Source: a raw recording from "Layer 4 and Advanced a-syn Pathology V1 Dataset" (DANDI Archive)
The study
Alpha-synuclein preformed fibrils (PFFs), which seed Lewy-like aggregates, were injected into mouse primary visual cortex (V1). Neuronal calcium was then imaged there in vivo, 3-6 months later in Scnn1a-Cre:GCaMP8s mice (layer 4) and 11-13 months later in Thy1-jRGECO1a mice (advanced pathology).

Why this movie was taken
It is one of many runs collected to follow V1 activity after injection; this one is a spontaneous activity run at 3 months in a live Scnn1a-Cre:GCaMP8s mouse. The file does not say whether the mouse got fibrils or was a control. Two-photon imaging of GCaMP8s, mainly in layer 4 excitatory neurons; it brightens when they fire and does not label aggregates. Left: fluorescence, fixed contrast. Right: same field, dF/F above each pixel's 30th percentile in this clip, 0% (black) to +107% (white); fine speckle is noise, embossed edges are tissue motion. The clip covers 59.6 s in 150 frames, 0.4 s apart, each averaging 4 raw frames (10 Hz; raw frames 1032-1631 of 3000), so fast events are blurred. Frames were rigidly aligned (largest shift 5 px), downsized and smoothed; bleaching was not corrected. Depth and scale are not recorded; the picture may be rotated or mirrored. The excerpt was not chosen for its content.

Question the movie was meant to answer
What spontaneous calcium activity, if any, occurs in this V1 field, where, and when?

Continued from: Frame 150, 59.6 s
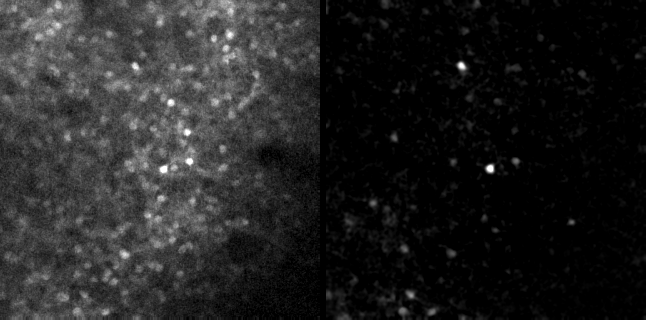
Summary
Layer 4 excitatory neurons combine thalamic and cortical input. Spikes admit calcium, GCaMP8s brightens, and the signal fades as calcium is cleared. Without a stimulus, firing here was sparse and scattered, with neurons taking turns. Some transients faded in about a second (0.4-1.6 s), whereas others lasted many seconds, probably through repeated spiking. One left-side neuron stayed raised, with fluctuations, from about 12 to 34 s while its neighbours came and went.

Lulls (about 5, 24 and 39 s) alternated with weak rounds of recruitment, mainly at upper right around 10-14 s and lower right at 20-23 s. The strongest coordinated activity was a central bout: a first group fired at 39.6-41.2 s, then a larger one, including several of the same cells, from 41.6 s. It peaked near 44 s, changed members and was fading by 50 s. Activity then fell, reappeared mostly at left and lower left from 55.6 s, and ended with an upper and a central neuron firing strongly. Most large diffuse lifts (about 6, 13-14, 20-22, 26, 39.6 and 43-44 s) came with cells in focus and are probably at least partly neuronal; those at about 2, 32-34, 37 and 41 s came with blur and are doubtful.

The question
The movie answers the question partly. Spontaneous activity is clearly present: compact somata rise far above baseline among quiet, equally sharp neighbours. At 0.0 and 15.2 s a few scattered cells are raised. At 45.2 s a central group is active together, with separate cells at top right and lower left, and at 59.6 s two somata dominate. Where and when strong bursts occur is therefore fairly clear. Weak events in blurred frames are not: at 32.0 s somata soften as the neuropil rises, so plane shift is likely. Field-wide steps with sharp cells could be shared input or a brightness change. Several bout members reach the top of the display range, so a flat level need not mean steady firing. Spike counts, fast synchrony and the driving input cannot be resolved, nor can any effect of fibrils, because treatment is unknown.

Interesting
1. The left-side neuron was active for some 20 s, outlasting several population lulls. It could have unusually persistent drive, weak inhibition or slow calcium clearance. I am moderately sure of prolonged elevation, less of its cause. Targeted cell-attached recording during imaging would separate spiking from clearance.

2. The central bout persisted as members replaced one another. Several members, including the lower of the central pair, had already fired at 39.6-41.2 s, and the soma between the trio and the pair became strongly active again by 58.8 s with its partners mostly quiet. This could reflect a flexible, locally connected ensemble. I am fairly sure of the sequence, unsure of connectivity. Test whether it recurs beyond chance across the full recording, then stimulate single members holographically.

3. The neuropil signal rose and fell across the field in steps of 5-10% within 0.4 s, often with cells in focus. Similar steps with steady focus occur in another run of this mouse and in another mouse, and mouse V1 layer 2/3 neuropil is coherent over at least 200 µm (PMC5519560), so shared, perhaps arousal-related input is plausible. My confidence in a neuronal part is moderate for the sharp lifts and low for those with blur. Recording running and pupil size, with a calcium-independent reference fluorophore and fast volumetric imaging, would separate input, brightness change and plane shift.

